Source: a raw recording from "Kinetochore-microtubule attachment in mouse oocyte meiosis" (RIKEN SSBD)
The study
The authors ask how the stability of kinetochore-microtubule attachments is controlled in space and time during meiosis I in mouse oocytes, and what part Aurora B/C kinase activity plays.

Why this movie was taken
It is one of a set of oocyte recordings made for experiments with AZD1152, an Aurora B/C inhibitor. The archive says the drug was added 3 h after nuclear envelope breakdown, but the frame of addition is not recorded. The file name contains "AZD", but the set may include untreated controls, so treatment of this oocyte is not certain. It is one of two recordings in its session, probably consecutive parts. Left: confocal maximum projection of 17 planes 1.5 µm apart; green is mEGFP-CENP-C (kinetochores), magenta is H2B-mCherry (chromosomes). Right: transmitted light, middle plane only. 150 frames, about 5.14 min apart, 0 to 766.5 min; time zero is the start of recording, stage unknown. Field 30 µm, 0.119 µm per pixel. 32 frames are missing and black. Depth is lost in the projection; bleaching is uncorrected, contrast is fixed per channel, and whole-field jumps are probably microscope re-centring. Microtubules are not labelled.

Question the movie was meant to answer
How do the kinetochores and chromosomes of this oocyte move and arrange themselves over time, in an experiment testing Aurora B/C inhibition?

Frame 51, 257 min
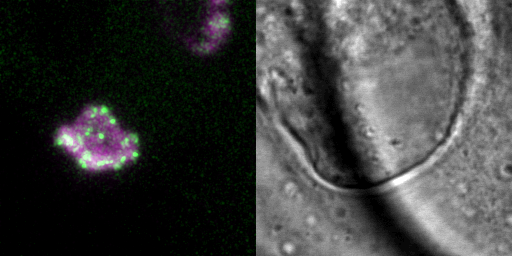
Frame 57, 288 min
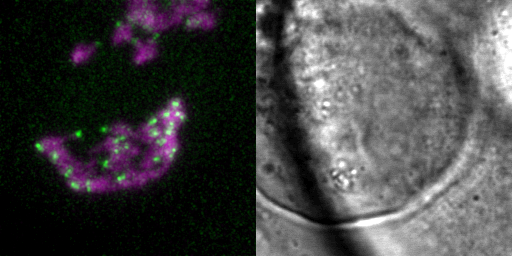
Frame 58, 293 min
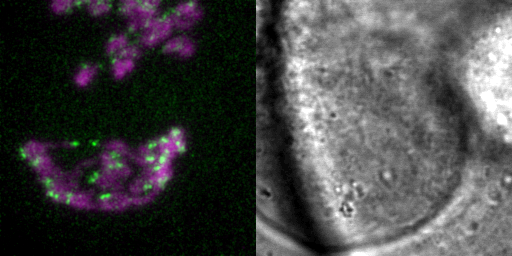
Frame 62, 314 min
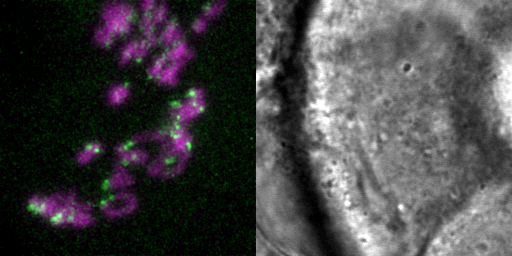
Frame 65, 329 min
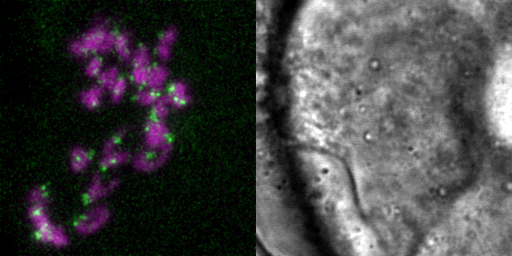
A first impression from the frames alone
Two CENP-C foci, held about 3 µm apart with chromatin on either side, snap together when one strand comes free. Seen: at 288-293 min two isolated CENP-C foci lie off the bulk chromatin. At 304 min the order along one line is H2B strand, focus, focus, chromatin. The free strand then shortens, and by 314 min one compact rod carries both foci at one end. Established: mouse chromosomes are telocentric, and sister centromeres stay joined by protected cohesin after anaphase I. Inference: the load came through the arms, pulled apart by the opening set, rather than through the kinetochores. Pericentromeric linkage would then have stretched several micrometres for at least two frames and recoiled without sister separation. This is close to an accidental pulling experiment on a sister centromere junction in a live oocyte. Early amphitelic pulling on the kinetochores is the main rival.

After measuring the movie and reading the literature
Split sister centromeres rejoin in a polar body
In one event in one mouse oocyte recording, what is probably a single two-chromatid chromosome of the polar body was drawn out straight with its centromeres 3 micrometres apart in projection, and over about 15 minutes the centromeres came back together, mostly before one arm came free.

After anaphase I each mouse chromosome is a dyad: two sister chromatids whose arms have lost cohesin but which stay joined near the centromere (established; REC8 retention read in PMC8629431). Mouse centromeres sit at one end, so a dyad can open like a hairpin. This movie may show one doing so, in what is probably the polar-body set, roughly 100 min after anaphase as the clumped chromosomes spread out. It is one event in the one movie that reaches this stage. The decisive tests (z-stack tracking, labelled microtubules, cutting, a repeat) could not be run.

Seen: at frames 57-59 two CENP-C foci lie in line between two H2B arms, one running to the left lobe and one to the central cluster. Centromeres face inward and arms outward, which argues strongly against bipolar pulling. Fitted spacing was 3.07, 2.27, 1.87, 0.86 and 0.59 um in frames 57-61; other neighbouring pairs were typically 0.64-0.76 um apart.

Are they sisters? The two arms have similar H2B mass (59 and 48), and the resulting rod (109-119) is close to one dyad with two foci at one end. Against this, the pair is not a mutual nearest pair at frame 57, and the left focus is then brighter than 90% of peaks. Maximum projection could have joined two chromosomes; I give that 12-15%.

The first reader's dynamics need correction. The foci were not held at 3 um and did not simply snap together. The strand stayed in projected contact with its lobe through frame 59 and was separate at frame 60 (saddle 0.067-0.099, then 0.024), yet the gap had already closed by 1.2 um. Release still seems to matter: across it the left focus moved about 0.9 um inward and the right hardly at all (approximate hand-picked reference).

My reading, at about 50%, is that arms trapped in separate clumps opened the dyad and a surviving link drew the centromeres together as the arms paid out. That mechanism is untested and the link is not seen: a thread test is marginal in two frames and negative in the third, and the opening falls in a missing frame. The main rival, about 30%, is microtubules drawing both kinetochores to one point; it fits the early closure and the stage but not the opening.

Nearest opened paper: PMC6680117, where sisters reach 1.6 um at metaphase II with kinetochores outward. What remains new is the inverted, roughly 3 um separation and return. It was not found in a limited search or in the source abstract; the source's full text was not available. The other movies end before anaphase. It is a good lead, not a measurement of centromere elasticity.

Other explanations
1. Kinetochore microtubules pull both sisters toward a common point between them, arms trailing (about 30%). For: kinetochores lead, closure begins before arm release, rates of 0.08-0.20 um/min are ordinary, and about 100 min after anaphase fits prometaphase II, when syntelic attachment occurs (PMC6680117). Against: it does not explain the opening, nor why the left focus moves mainly when its arm frees. It would also allow cohesion to have been lost already. Untested: microtubules are unlabelled.

2. Two different chromosomes or crossing strands brought together by the maximum projection (about 12-15%). For: frame 57 is not a mutual pair, the left focus is bright there, z is lost. Against: collinearity, arms of about half the rod's mass, and a final body with about one dyad's H2B and two foci.

3. Early amphitelic pulling, the first reader's main rival (under 5% for frames 57-60). It would put kinetochores outward with chromatin between; the reverse is seen. It may explain the later widening to 1.2-1.6 um.

4. Display, noise or frame artefact (about 1%). Foci persist for consecutive frames, with no black frame between 57 and 68.

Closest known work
NEAREST, opened: PMC6680117: live mouse oocytes with the same two labels; inter-centromere distance 0.5 um at early prometaphase II rising to 1.6 um at metaphase II, linked to biorientation. Same: sister centromeres over 1 um apart while the dyad persists. What is left as new: about 3 um apart in projection, centromeres facing inward with arms outward, in a polar-body set, then closing. One event.
PMC8629431 (opened at passages): REC8 lost from arms at anaphase I but kept at pericentromeres and often centromeres, some to telophase I. Supports a possible link; no mechanical opening in the passages read.
PMC2938479 (opened at passages): stretching and condensin-dependent recoil of yeast chromosome arms in anaphase. Stretch and recoil in vivo are the same; it is within-arm and spindle-led.
PMC5454377 (opened at passages): wider sister-kinetochore distance in aged mouse MII eggs, from spreads.
PMC7617652 (opened at passages): SGO2 bridge between human sister kinetochores; pairs without it lie further apart. No load or recovery in the passages read.
PMC3338505 (not opened; abstract): centromeric ultrafine bridges in mitosis, a candidate for an H2B-poor link only.

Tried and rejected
Amphitelic stretch during frames 57-60: rejected by the inward-facing kinetochores. A snap at release: not supported, because more than half of the closure preceded it. H2B thread in the gap: marginal in two frames and absent in the third. Tracing the opening back: frame 56 is black and the pair is not identifiable at 55. Clean single-kinetochore photometry: inconclusive, because many foci merge and the left focus is over the 90th percentile at frame 57. Repeat in other movies: wrong stage. Later splitting into separate chromatids: not seen through frame 68, though spacing widens to 1.62 um. A last search for hyperstretched sister centromeres was refused because the allowance was spent, so the literature check is limited.

